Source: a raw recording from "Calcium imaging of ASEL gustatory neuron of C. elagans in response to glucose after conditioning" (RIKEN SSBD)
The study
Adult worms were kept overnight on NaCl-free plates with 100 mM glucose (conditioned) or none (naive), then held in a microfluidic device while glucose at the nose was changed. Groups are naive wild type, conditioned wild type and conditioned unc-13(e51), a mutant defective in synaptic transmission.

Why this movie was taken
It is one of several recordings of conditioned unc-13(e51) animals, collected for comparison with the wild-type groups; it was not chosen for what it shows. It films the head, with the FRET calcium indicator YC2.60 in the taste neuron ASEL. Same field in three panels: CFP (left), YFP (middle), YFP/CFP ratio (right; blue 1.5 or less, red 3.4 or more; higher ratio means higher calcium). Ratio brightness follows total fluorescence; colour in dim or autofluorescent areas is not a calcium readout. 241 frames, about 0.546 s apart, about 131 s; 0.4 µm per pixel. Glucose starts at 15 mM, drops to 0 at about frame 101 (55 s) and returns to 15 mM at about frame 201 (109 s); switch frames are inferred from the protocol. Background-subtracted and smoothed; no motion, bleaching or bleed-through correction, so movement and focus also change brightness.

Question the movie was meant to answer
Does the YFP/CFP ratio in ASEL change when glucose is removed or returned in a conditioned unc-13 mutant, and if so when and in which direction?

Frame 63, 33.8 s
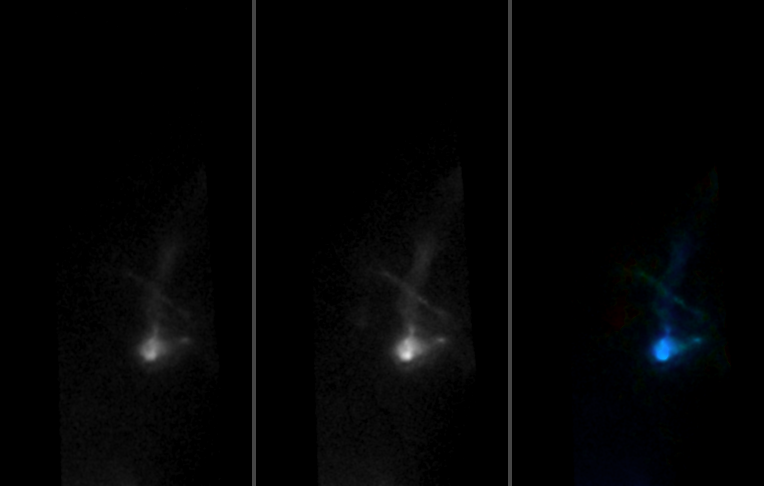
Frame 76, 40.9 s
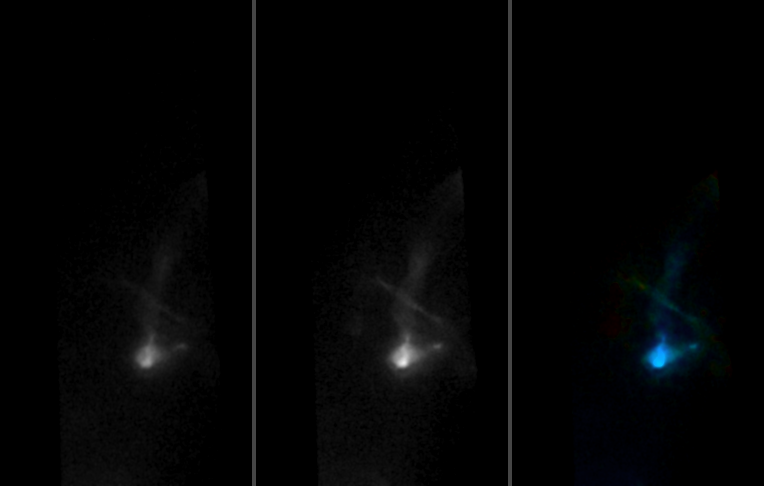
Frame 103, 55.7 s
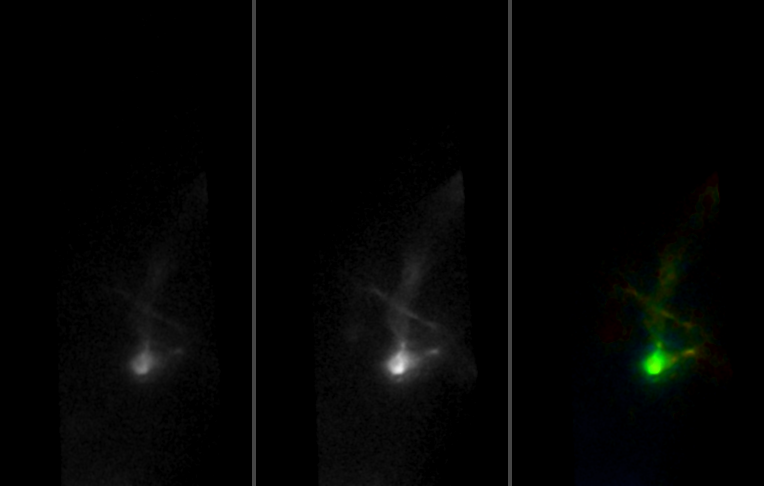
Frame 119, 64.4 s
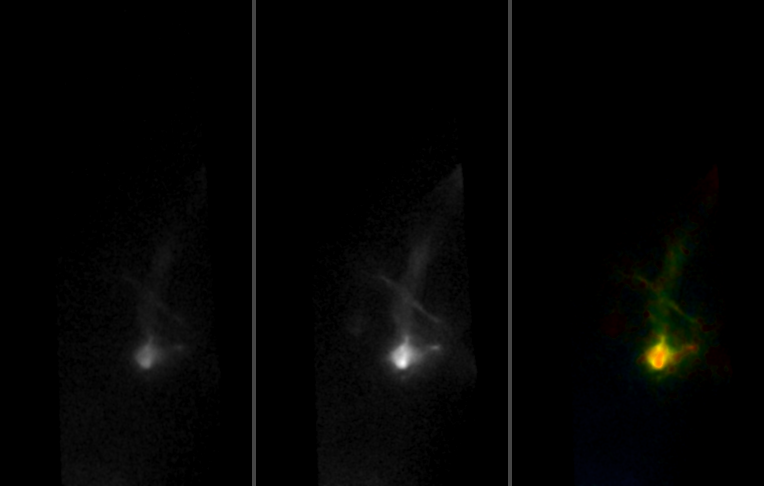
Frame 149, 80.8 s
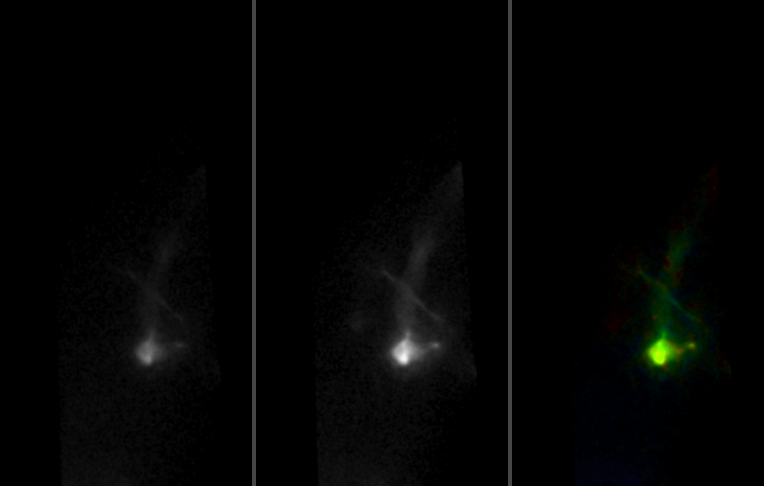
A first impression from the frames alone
ASEL calcium rises strongly when glucose is removed in an unc-13 mutant, opposite in direction to its salt ON response. Frames: the soma ratio is 1.96 at 54.6 s, 2.24 at 55.1 s, 2.61 at 55.7 s and about 3.3 near 63 s. CFP dims while YFP brightens, which movement or defocus would not produce. Knowledge: ASEL is an ON cell for NaCl, and unc-13 impairs vesicle priming. Inference: glucose removal excites ASEL or releases it from inhibition, probably without normal synaptic input. Peptides, gap junctions, and osmotic or flow changes at the switch remain possible.

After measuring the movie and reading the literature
Taste neuron switches on when glucose is removed
In this worm, and clearly in two of the three synaptic-release mutants examined, removing glucose from the nose quickly raised calcium in the left salt-tasting neuron, a real effect that the source study already reports and plots.

ASEL is the left-hand salt-tasting neuron of C. elegans, known for responding to increases in certain ions. The first reader saw its calcium rise when glucose was taken away in an animal whose synaptic release is impaired by unc-13(e51). That observation is correct. The ratio sits at 1.89 (SD 0.036), reads 1.96 at frame 101, 2.24 at 102 and 2.58 at 103, and peaks at 3.34 at frame 116. CFP falls about a quarter while YFP rises about 15%. The processes rise with the soma within one or two frames, while body tissue does not change. The ratio stays raised, with a dip near frame 130, and falls to 1.86 after glucose returns. No window away from the switch shows as large a rise; disc size does not matter, and a false background offset would have to be about half the CFP signal. Smoothing, alignment or background subtraction therefore did not create it.

Repetition is good but not universal. Counting this movie, 4 of 6 animals rise at the switch by more than in any other window: 2 of 3 unc-13, the one conditioned wild type and, marginally, 1 of 2 naive. One unc-13 animal responds late and irregularly, and naive_8's rise is within its own unprompted range. In unc-13_6 calcium began to fall before glucose returned, and naive_8 peaked again after it returned.

The best explanation is a stimulus-locked ASEL response to the glucose downshift that does not need normal UNC-13-dependent transmission. The timing is seen; the cause and mechanism are not tested here. There is no sham switch, and the switch time is inferred from the protocol. An osmotic cause is unlikely because buffer osmolarity was adjusted to 350 mOsm with glycerol. A general flow artefact is unlikely because the right-hand partner ASER does not respond. Peptides, gap junctions and residual release remain open.

The source, PMC10503759, was found afterwards and read. Its abstract says ASEL activity increases when glucose decreases. Its Results say calcium stays high during low glucose and drops on return, and that conditioned unc-13 responded at the wild-type level (Fig 2C bottom and 2D, n = 12). It concludes that synaptic transmission is not required and that neuropeptides are not excluded, and contrasts this with activation by increased Na+. The finding, its inference and its main caveat are thus all in the paper. The captions say the data are plotted, though I could not view the figures. What remains is variation between single animals. The finding is real and correctly read, but as a discovery its interest is low.

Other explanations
1. Motion, focus, bleaching, background subtraction or display processing: about 1%. Against: opposite channel changes, flat tissue, insensitivity to disc size, implausibly large offset needed, reversal.
2. Osmotic change at the switch: about 3%. Against: Methods adjust buffer to 350 mOsm with glycerol and ASER did not respond. The wording does not explicitly say each glucose level was matched, and matching would swap glycerol for glucose (inference), so a glycerol effect is not excluded by these data.
3. Flow or valve effect: about 3%. Against: raised for about 50 s, falls at the second switch here, ASER silent. No sham switch in the dataset opened.
4. Spontaneous transient by chance: under 1% in this movie (no control window as large), but it cannot be excluded for naive_8 and unc-13_4.
5. Indirect drive by peptides, gap junctions or residual release, as the route of a real response: perhaps 15-20%, a judgement; untested.

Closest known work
PMC10503759 (opened) is nearest and is the source: same neuron, mutant, conditioning, stimulus, direction, inference and peptide caveat. It reports group averages; this is one of its animals. What is left as new: nothing of substance, beyond single-animal variability (late, irregular unc-13_4; early fall in unc-13_6). PMC6401061 (not opened, abstract): NaCl evokes all-or-none depolarisation in ASEL; opposite polarity, no glucose. PMC6333676 (not opened, abstract): ASEL/ASER and NaCl changes; no glucose removal in the abstract.

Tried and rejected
Movement or focus as cause: rejected. Tissue-wide or background change: rejected, control tissue flat. Disc size and CFP offset: cannot produce it. Repeated frames, saturation: none or minor. My earlier statement that all five other movies rise was too broad: two fail the time-lock test. Soma-versus-process order: too coarse; nose tip too dim to trust. Searches showed no independent ASEL glucose-removal report; that is a limited open-access search.

